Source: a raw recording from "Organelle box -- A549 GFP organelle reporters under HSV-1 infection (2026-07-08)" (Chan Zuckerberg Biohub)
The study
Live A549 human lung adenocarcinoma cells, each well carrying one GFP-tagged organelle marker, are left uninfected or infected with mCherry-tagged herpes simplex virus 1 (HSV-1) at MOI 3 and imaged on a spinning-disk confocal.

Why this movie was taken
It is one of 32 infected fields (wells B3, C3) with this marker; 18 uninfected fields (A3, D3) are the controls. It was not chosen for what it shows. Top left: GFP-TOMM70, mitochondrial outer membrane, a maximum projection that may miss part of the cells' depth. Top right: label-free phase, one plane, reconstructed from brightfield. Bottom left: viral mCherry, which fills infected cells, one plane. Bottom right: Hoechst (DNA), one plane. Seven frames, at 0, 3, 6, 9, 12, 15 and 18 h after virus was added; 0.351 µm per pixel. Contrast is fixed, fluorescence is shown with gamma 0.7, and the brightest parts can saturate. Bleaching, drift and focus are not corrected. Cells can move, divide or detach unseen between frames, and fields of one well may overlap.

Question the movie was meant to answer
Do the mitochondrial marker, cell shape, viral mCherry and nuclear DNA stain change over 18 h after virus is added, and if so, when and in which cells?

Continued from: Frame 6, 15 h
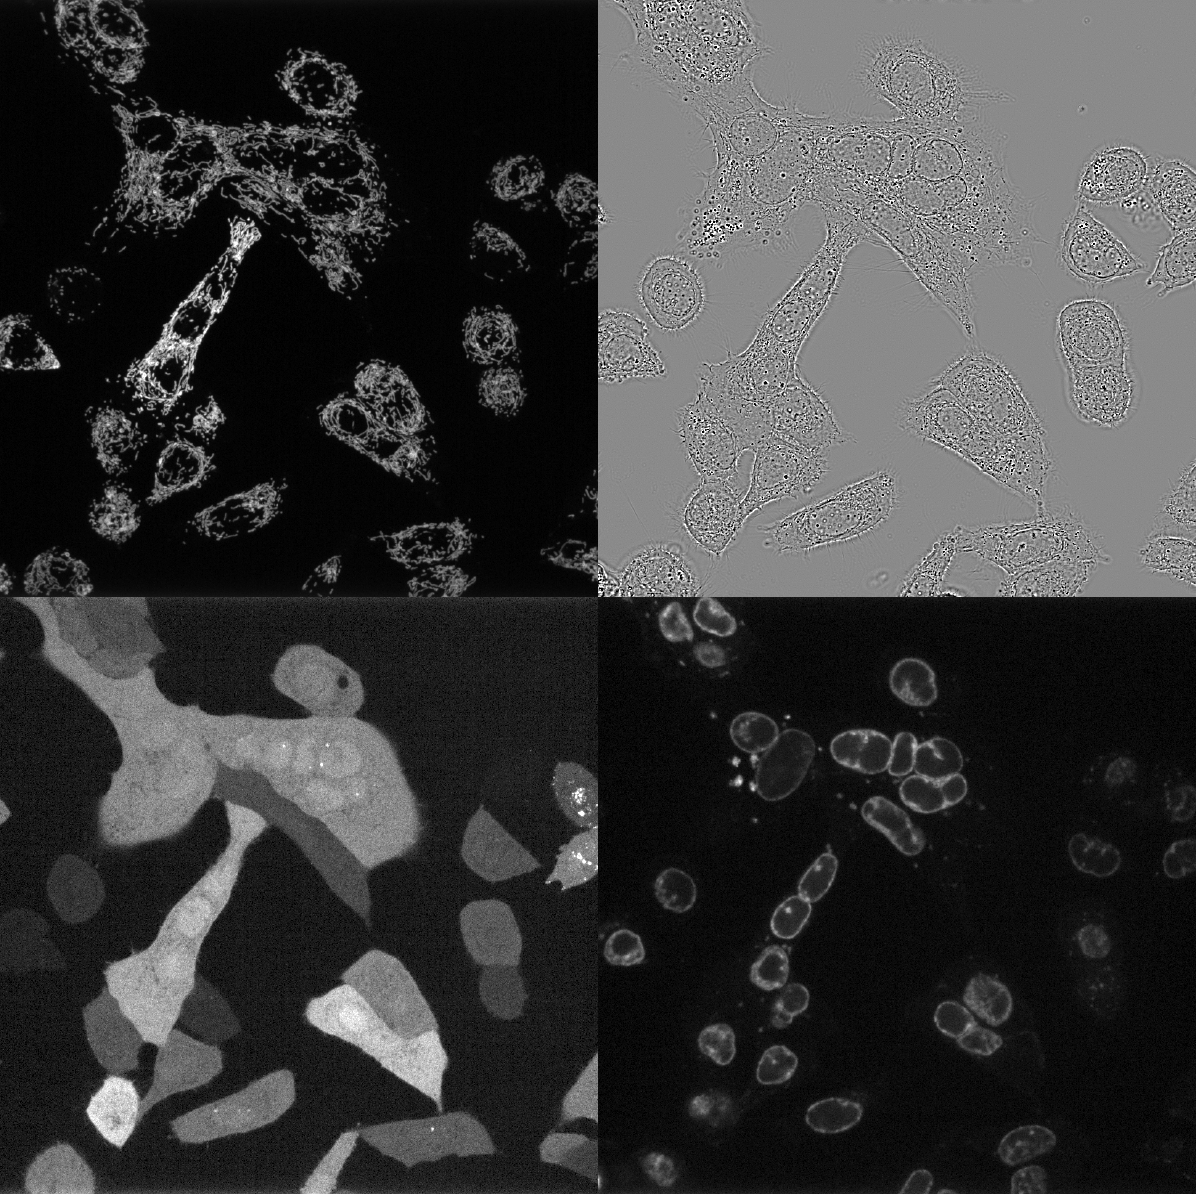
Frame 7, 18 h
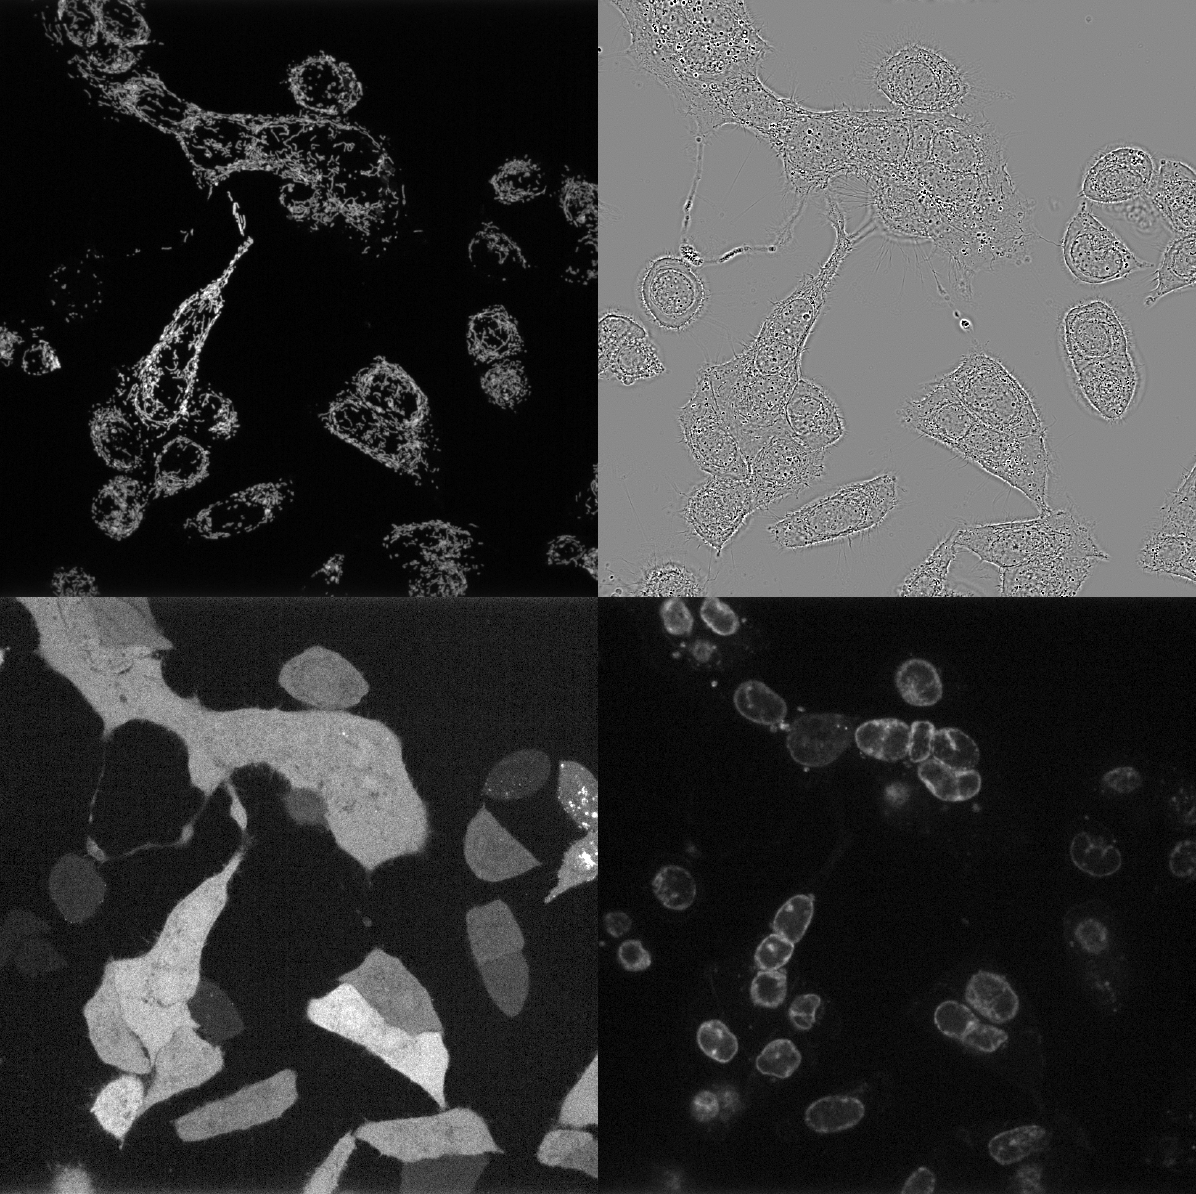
The infected cells are losing their hold on the substrate but not yet lysing. The syncytium's left lobe has withdrawn, leaving mCherry-filled retraction fibres, and its large, dim nucleus now lies closer to the right-lobe nuclei. The chain has stretched into a thin tether that still carries TOMM70-marked mitochondria, while its nuclei crowd lower down. Weakened adhesion with continuing contraction would explain both.

The elongated cell has probably shrunk into the small, dim body beneath the island; its distinct mCherry level argues against fusion. The chain's left and lower neighbours have brightened markedly, the left one nearly threefold, through rising viral expression or leakage from the chain, though borders remain. Another small cell touching the chain has hardly changed, so contact alone does not pass the reporter on. A right-hand cell that was barely detectable at 15 h is now clearly, though weakly, positive, consistent with slow infection or secondary spread.

Nuclear mCherry excess has largely faded, perhaps because retracting cytoplasm thickened, or the focal plane shifted. Syncytial mitochondria are short and scattered, yet the chain keeps longer threads, so fragmentation remains uneven.

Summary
HSV-1 delivers its genome to the nucleus, expresses genes in a cascade, replicates DNA and makes glycoproteins that can fuse cells. At 0 h the A549 cells had no detectable viral mCherry and mostly short TOMM70-marked mitochondria. By 3 h many mitochondria had lengthened, and one cell had probably divided. At 6 h faint mCherry appeared in a few cells and Hoechst-dark spaces opened in a few nuclei, one of them reporter-negative. By 9 h mCherry filled many cells unequally and chromatin had moved to the rims of many nuclei, as expected when replication compartments expand. The upper island's nuclei gathered inside one mCherry outline joined to the vesicle-rich cell, probably a syncytium; the bright-TOMM70 chain, and two of the three lower-right cells, probably also fused. From 12 to 18 h mCherry rose, many nuclei became hollow, and mitochondria shortened in many cells, though unevenly. By 18 h the syncytium's left lobe had withdrawn, leaving fibres. Most cells remained attached, and no lysis was evident.

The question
Yes for all four, compared with uninfected fields. Viral mCherry is absent at 0 and 3 h, faint at 6 h, widespread by 9 h and stronger in many cells by 18 h; uninfected fields stay at background. Nuclei develop dark interiors with bright rims, in a few cells at 6 h and in many from 9 to 12 h, including weakly positive ones; uninfected nuclei stay textured. Overall Hoechst dimming occurs in both. Cells retract from 6 h, before most are detectably positive: the covered area falls from about 69% to 52%, while three uninfected fields keep filling in. TOMM70 threads lengthen at 3–6 h and shorten again from 12 h, without following mCherry level cell by cell; three uninfected fields show neither change. Other HSV-1 studies report elongation, with fragmentation late [PMC11045090]. TOMM70 brightness falls by about a third here and about a quarter in two uninfected fields, so much of the general dimming is probably bleaching. The controls are a few fields from other wells, so they tie these changes to virus exposure, not to a mechanism.

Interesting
1. Fusion seems selective. The elongated cell touched the syncytium yet kept a sharp mCherry border at 15 h, at about a third of its level, while the syncytium's two lobes matched. It may lack enough viral glycoprotein or fusion receptor. Moderately sure; test with dye-transfer or photoactivation assays, and gB- or gD-blocking antibodies.

2. Nuclear remodelling is partly uncoupled from reporter level. A small cell below the bright pair had a Hoechst-dark space at 6 h without detectable mCherry, and was still only weakly positive at 18 h. Reporter accumulation may lag behind DNA replication or be limited separately. Fairly sure of the mismatch, unsure of the cause; test by staining ICP8 and viral DNA in cells with tracked mCherry, with and without a polymerase inhibitor.

3. Two right-edge cells carry bright mCherry puncta from 12 h, and one is already speckled at 9 h while its cytoplasm is weak. They may be reporter aggregates, viral assemblies or endolysosomal cargo, perhaps from neighbours. Sure of the puncta, not their identity; test with LAMP1, capsid and glycoprotein co-staining.

